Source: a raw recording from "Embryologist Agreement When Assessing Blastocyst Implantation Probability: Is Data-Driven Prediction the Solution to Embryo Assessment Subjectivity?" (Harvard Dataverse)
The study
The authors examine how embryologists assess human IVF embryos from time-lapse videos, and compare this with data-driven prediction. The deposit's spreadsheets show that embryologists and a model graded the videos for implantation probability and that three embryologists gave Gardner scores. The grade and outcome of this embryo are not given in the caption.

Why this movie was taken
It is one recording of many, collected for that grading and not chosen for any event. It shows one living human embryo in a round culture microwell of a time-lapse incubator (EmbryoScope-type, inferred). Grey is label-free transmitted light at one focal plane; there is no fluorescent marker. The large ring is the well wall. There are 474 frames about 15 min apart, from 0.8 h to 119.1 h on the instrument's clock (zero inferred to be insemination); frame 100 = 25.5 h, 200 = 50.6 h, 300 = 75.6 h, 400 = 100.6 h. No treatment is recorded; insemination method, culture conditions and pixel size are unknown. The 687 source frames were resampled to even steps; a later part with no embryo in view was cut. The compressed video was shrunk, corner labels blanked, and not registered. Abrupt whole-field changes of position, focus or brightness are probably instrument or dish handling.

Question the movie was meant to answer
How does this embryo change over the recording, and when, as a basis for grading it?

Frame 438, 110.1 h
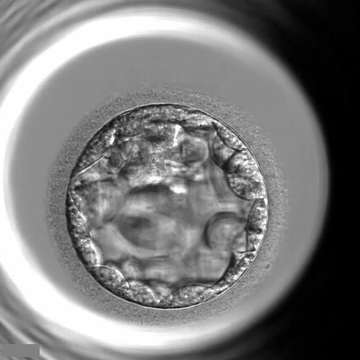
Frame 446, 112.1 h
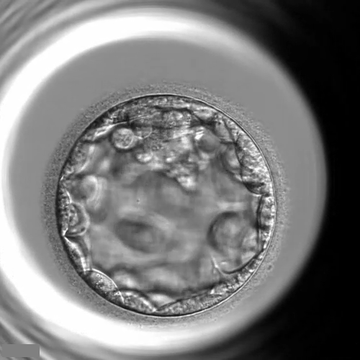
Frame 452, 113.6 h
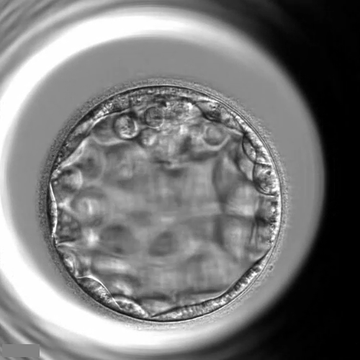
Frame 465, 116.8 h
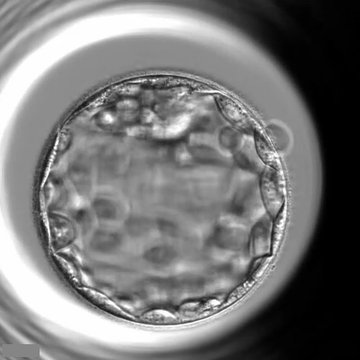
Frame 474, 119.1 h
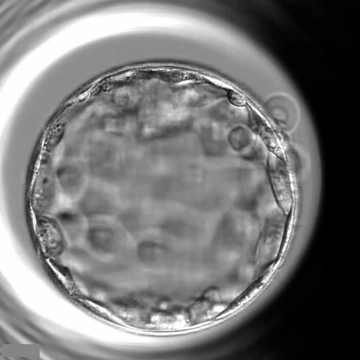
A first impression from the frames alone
Extrazonal spheres emerge about a right angle from where the polar body sat, as an ICSI puncture would predict. Seen: one sphere appears outside the coat at 115.1 h and a second beside it at 117.3 h. By eye, the angle at the embryo centre between this site and the retained polar body's position (0.8 to about 102 h) is roughly 90 to 100 degrees. That body barely changes place, so the coat probably did not turn much. Established: ICSI operators usually hold the polar body at 6 or 12 o'clock and inject at 3 o'clock, leaving a small hole. Inference: trophectoderm blebs or processes may be herniating through the old needle track under expansion pressure. The match in a single plane could be chance, and insemination method is not recorded.

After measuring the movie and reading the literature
Bubbles leave the embryo coat before hatching
Late on day 5 two clear bubbles swell outside one small region of this human embryo's coat, about a quarter-turn from the first polar body, as an old sperm-injection hole might allow; but of the two embryos with such bubbles only this one shows that angle, so the cause is untested.

First, what could not be tested: the cause. The record gives no insemination method, there is one focal plane, and no hole was resolved. Of two embryos with such spheres, only this one shows the near-right angle.

Seen: late on day 5, as the blastocyst stretches its coat thin, a clear sphere appears outside the coat on the upper right, and about two hours later a second appears beside it. Onset is sharp: the medium there is featureless to frame 457 and structured from 458, while a clean neighbouring patch stays flat. Both persist to the end and splay apart around what looks like one granular neck. The likeliest reading, inferred, is trophectoderm blebbing through a small weak spot under expansion pressure.

The geometry was assumed by the first reader; I measured it. Coat texture rotates by no more than 0.4 degrees in sampled frames 1-420, and about 1.5 degrees up to frame 456 in five of seven sectors; the other two show a 3.5-4 degree jump that I read as a mis-lock. PB1 lies 90-94 degrees from sphere 1, but 98-103 from sphere 2, and PB2 lies 72-76 from sphere 1. Landmarks were read by hand.

Could the data handling have made this? Nearest-frame resampling, shrinking and compression cannot make growing spheres while a control patch stays flat. Projection is the real limit: a single plane gives an in-plane angle, the spheres look out of focus, and out-of-plane turning is unmeasured. Averaging the coat over frames could hide a narrow track.

Was it a needle hole? The egg is cumulus-free at 0.8 h and gives off its second polar body within about four hours, which makes ICSI likely by inference. Operators conventionally place PB1 at 6 or 12 o'clock (established knowledge, not tested here). Against it: no channel is visible at that bearing in early averages, a weak test without a positive control; chance gives an angle within 10 degrees of 90 in 11-17% of cases; and CDYK_1028, the 1 of 3 other movies with clear spheres, shows about 42-72 degrees, with its coat unturned to frame 355. In mouse, drilled embryos finally hatched elsewhere than the breach.

The kind of event is known. PMC8933899, the nearest paper opened, relates cell herniation through a small slit in ICSI blastocysts and says the pipette leaves a hole. PMC7015891 cites small trophectoderm projections in both IVF and ICSI embryos, the main rival. Left as new is one embryo's measured angle.

Verdict: spheres and angle confirmed in this embryo; needle-track cause undecided (about 35%). The useful next step is to score PB1-to-herniation angle across the 143 movies with insemination method as the control.

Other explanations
1. Trophectoderm projections crossing a coat with no needle hole: about 37%. For: small projections cited for both IVF and ICSI embryos in PMC7015891; sibling angle not near 90. Against: both spheres come from one small region, which suggests one weak spot.
2. Local coat defect of other origin (stripping damage, laser, thin spot): about 16%. For: one site. Against: no opening seen in early averages, which is a weak test; laser use unrecorded.
3. Polar body or cleavage fragments squeezed out: about 6%. For: small vesicles inside the coat on the right flank near frame 340. Against: the polar body sat at about +65 degrees, not at the site.
4. Free debris or a bubble resting on the coat: about 5%. Against: grows at one site for 17 frames with a second beside it.
5. Focus, compression or resampling artefact: about 1%. Against: a clean control patch is flat at onset.

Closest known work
Nearest opened: PMC8933899 (passages). It relates that an earlier study (its ref 33, Inoue et al. 2019; not found, not read) saw a small slit in the coat of some ICSI blastocysts with herniating trophectoderm cells, says the injection pipette leaves a small hole, and mentions herniation of one or a few cells in its own time-lapse embryos. Same: mechanism and stage. Differs: no polar-body angle in the passages read. Left as new: only the measured coat rotation and PB1-to-sphere angle in this one embryo.
PMC7015891 (opened, passages): mouse hatching site relative to inner cell mass; its introduction cites small trophectoderm projections through the coat in IVF and ICSI embryos. Differs: no polar body reference found.
PMC5911372 (opened, passages): mouse; cytoplasm leaks through a coat breach in hypotonic medium; drilled embryos finally hatched from another place. It speaks against equating a breach with the hatching site.
PMC11532623 (opened, passages): small artificial slits give 8-shaped hatching. Differs: later, larger herniation.
PMC5383253, PMC4682972 (not opened; abstracts): mouse 8-shaped hatching.

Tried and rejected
Automatic circle fitting of the late blastocyst failed against the bright well wall (inconsistent centres and radii; ring-signal angles swamped by the wall), so centres and landmarks were read by hand, with about 2 degrees of spread between centres. Search for a needle track in registered polar averages: nothing distinctive at -26 degrees; a faint oblique streak near -130 degrees, about 165 degrees from PB1, is not interpreted. EYVX_1309 right edge unscorable. Patch texture after frame 465 not used.

